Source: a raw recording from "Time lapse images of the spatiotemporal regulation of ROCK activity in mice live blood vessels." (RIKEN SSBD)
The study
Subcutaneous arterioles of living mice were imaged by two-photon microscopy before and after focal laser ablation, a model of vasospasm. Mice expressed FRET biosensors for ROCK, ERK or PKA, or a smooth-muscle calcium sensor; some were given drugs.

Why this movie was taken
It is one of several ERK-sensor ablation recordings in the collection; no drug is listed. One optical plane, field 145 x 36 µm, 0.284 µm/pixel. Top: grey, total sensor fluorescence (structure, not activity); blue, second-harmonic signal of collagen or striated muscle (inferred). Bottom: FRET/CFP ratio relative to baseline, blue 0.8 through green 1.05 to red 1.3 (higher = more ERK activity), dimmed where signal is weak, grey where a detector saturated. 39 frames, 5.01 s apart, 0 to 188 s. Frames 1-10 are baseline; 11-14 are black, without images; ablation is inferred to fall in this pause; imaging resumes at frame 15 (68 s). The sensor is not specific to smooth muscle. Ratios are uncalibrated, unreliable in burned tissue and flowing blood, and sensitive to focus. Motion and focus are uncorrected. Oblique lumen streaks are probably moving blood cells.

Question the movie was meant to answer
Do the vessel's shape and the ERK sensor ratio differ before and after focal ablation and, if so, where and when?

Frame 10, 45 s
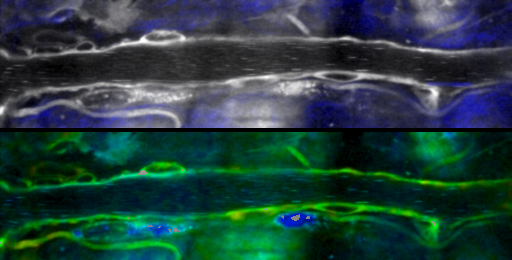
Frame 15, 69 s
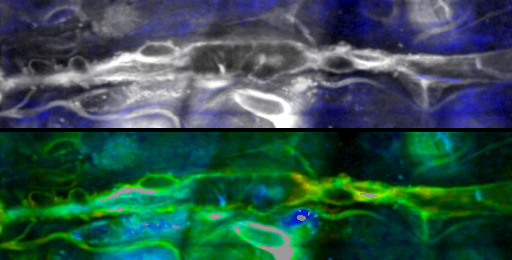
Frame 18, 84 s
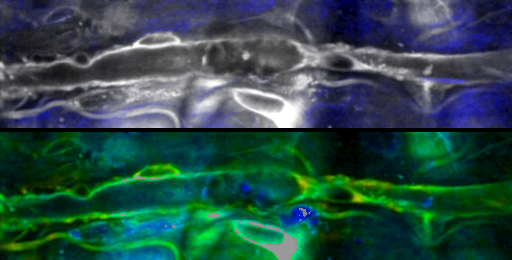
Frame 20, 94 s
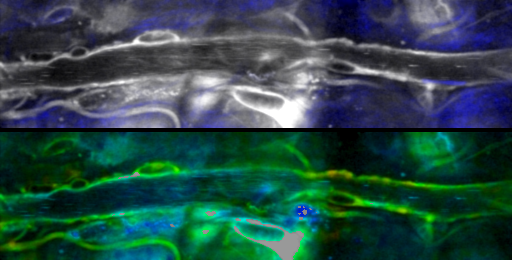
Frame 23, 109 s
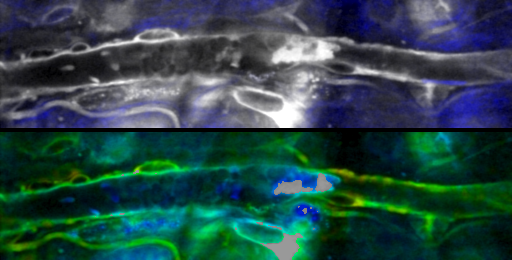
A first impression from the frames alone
A single bright body creeps toward the wound while the pinch is still shut. Seen: one short bright body with a low ratio sits in the narrowed channel at 69 s. It appears progressively nearer the pinch to 84 s, and probably again at 89 s, for a total of very roughly 15 to 20 µm. Inference: the pinch is closed, so a widening channel beyond it must fill from the far side. The body may be carried backward by this refilling, as relaxing muscle lets the stretch expand. If so, reopening on this side starts as retrograde filling, and the pinch may be loaded from both sides before it gives way. Vessel lengthening or tissue shift could mimic the movement, and identity between frames is not certain.

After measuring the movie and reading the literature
Particle drifts back toward a pinched-shut artery
After a laser wound pinched a small mouse artery shut, one blood-borne particle beyond the pinch drifted about 19 micrometres toward it in 20 seconds while that stretch widened, which may mean the far side began to refill backward, but this was seen only once.

When a small artery is wounded its muscle can clamp shut. It may reopen because blood pushes through from the feeding side, or the far side may relax and fill backward first. Three limits come first: flow direction and complete closure of the pinch were not measured directly, and strict closed-end filling failed its test. The case is one body in one of four movies.

What is seen. A short bright body lies right of the pinch when imaging resumes. The detectors find it in frames 15 to 19 and find no such body in the baseline frames tested. It moves 18.0 um toward the wound in 20 s, while the adjacent landmark moves 0.6 um the other way. It lies between the walls, then dims against the tapered wall in frame 19. At up to 1.5 um/s it is too fast for crawling (established knowledge), so fluid probably carried it. The observation is confirmed.

What is inferred. The lumen opens toward the pinch as the body advances. It gains 323 um3 while the body sweeps 546 um3, a ratio of 0.59 (0.45 to 0.71), and the volume ahead of the body falls from 394 to 171 um3. Widening can therefore account for part of the movement; a particle in the fast centre stream, lumen outside the plane or a leak must supply the rest. The left vessel is still clamped at x about 120-150 until frame 18, after the body starts to move, and the pinch shows no gap until frame 20, although a grey-level closure test could not separate frames 19 and 20. Left is probably upstream: the clot tail runs right, and late streaks slope down-right against the vessel's slope, meaning rightward flow if the scan runs downward. Scan direction is unrecorded, and body lean and baseline streaks did not settle it. Muscle relaxation as the cause is untested.

Could processing produce it? Smoothing and slow scanning can blur and tilt a body and hide events between frames, but would not create an ordered 18 um track against fixed landmarks; consecutive frames are not repeats. A single plane can hide a leak or swap one body for another.

It does not repeat: none of three other movies shows it. In 200625_03 the compartment right of the wound opened outward from the wound and its body moved away. The other two could not decide.

Backward flow beyond a blocked artery is known from collaterals (PMC7067739). What is left as new is one brief, slow instance during spontaneous reopening. The record is silent and the source paper was not found.

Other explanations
Backward flow driven by an unseen leak or sink (wound, pinch, branch), about 17%: fits the swept volume exceeding the lumen gain; no sink is seen.
Forward filling, with the right side really upstream, about 12%: the clot tail and streak slopes argue against it, but both are indirect. Baseline streaks are horizontal and give no direction; streaks in frames 20-24 follow the vessel and do not help either.
Different bodies in different frames, about 7%: against it, one main candidate per frame, none in the baseline, and an ordered track; five independent positions would fall in this order by chance 1 time in 120. For it, shape and lean change between frames (dx/dy 0.34, 0.08, -0.03, -0.52).
Active crawling, about 2%: 88 um/min is too fast (established knowledge).
Tissue shift, stretching or a processing artefact, about 2%: landmarks moved 0.6 um the other way, and consecutive frames differ by 9-17 grey levels, so none is repeated.

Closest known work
Nearest: PMC7067739 (opened, passages). Two-photon imaging shows reversed red-cell flow in pial arterioles fed by collaterals right after a rat cerebral artery branch is tied. Same: the vessel beyond a block fills backward. Differs: sustained collateral flow past a permanent tie in brain. Left as new: a single slow, brief backward drift during spontaneous reopening of a spastic skin arteriole.
PMC8395146 (opened, passages): pial microvasospasm and leukocyte plugging; no hit for 'retrograde'.
PMC8929553 (opened, word search only): two-photon single-vessel thrombosis; no match for reversed flow.
PMC7383902 (opened, passages): FRET biosensor review; matches concern cancer.
PMC1324794 (recalled from memory, not in the open collection): unread, a lead only.

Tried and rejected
Strict closed-end plug flow: rejected, volume ahead of the body fell from 394 to 171 um3.
Automatic wall tracing: rejected, it caught a hazy oblique band and the body itself. Edges were read by eye instead, with 1.5 px simulated error; the ranges for frames 15 and 16 are uninformative.
Column-minimum grey as a test of closure: failed on the right and at the pinch, where frames 19 and 20 overlap.
Body lean as a gauge of scan direction: inconclusive. The fastest frame (18) leans as leftward motion under a downward scan predicts, but frame 15 leans the other way.
Baseline streaks as a gauge of flow direction: uninformative.
Rightmost-debris tracking: noisy before frame 35; only frames 35-39 are used.
Agreement between top and bottom panels is not counted as independent, since both come from the same detectors. The low ratio is not read as ERK activity.

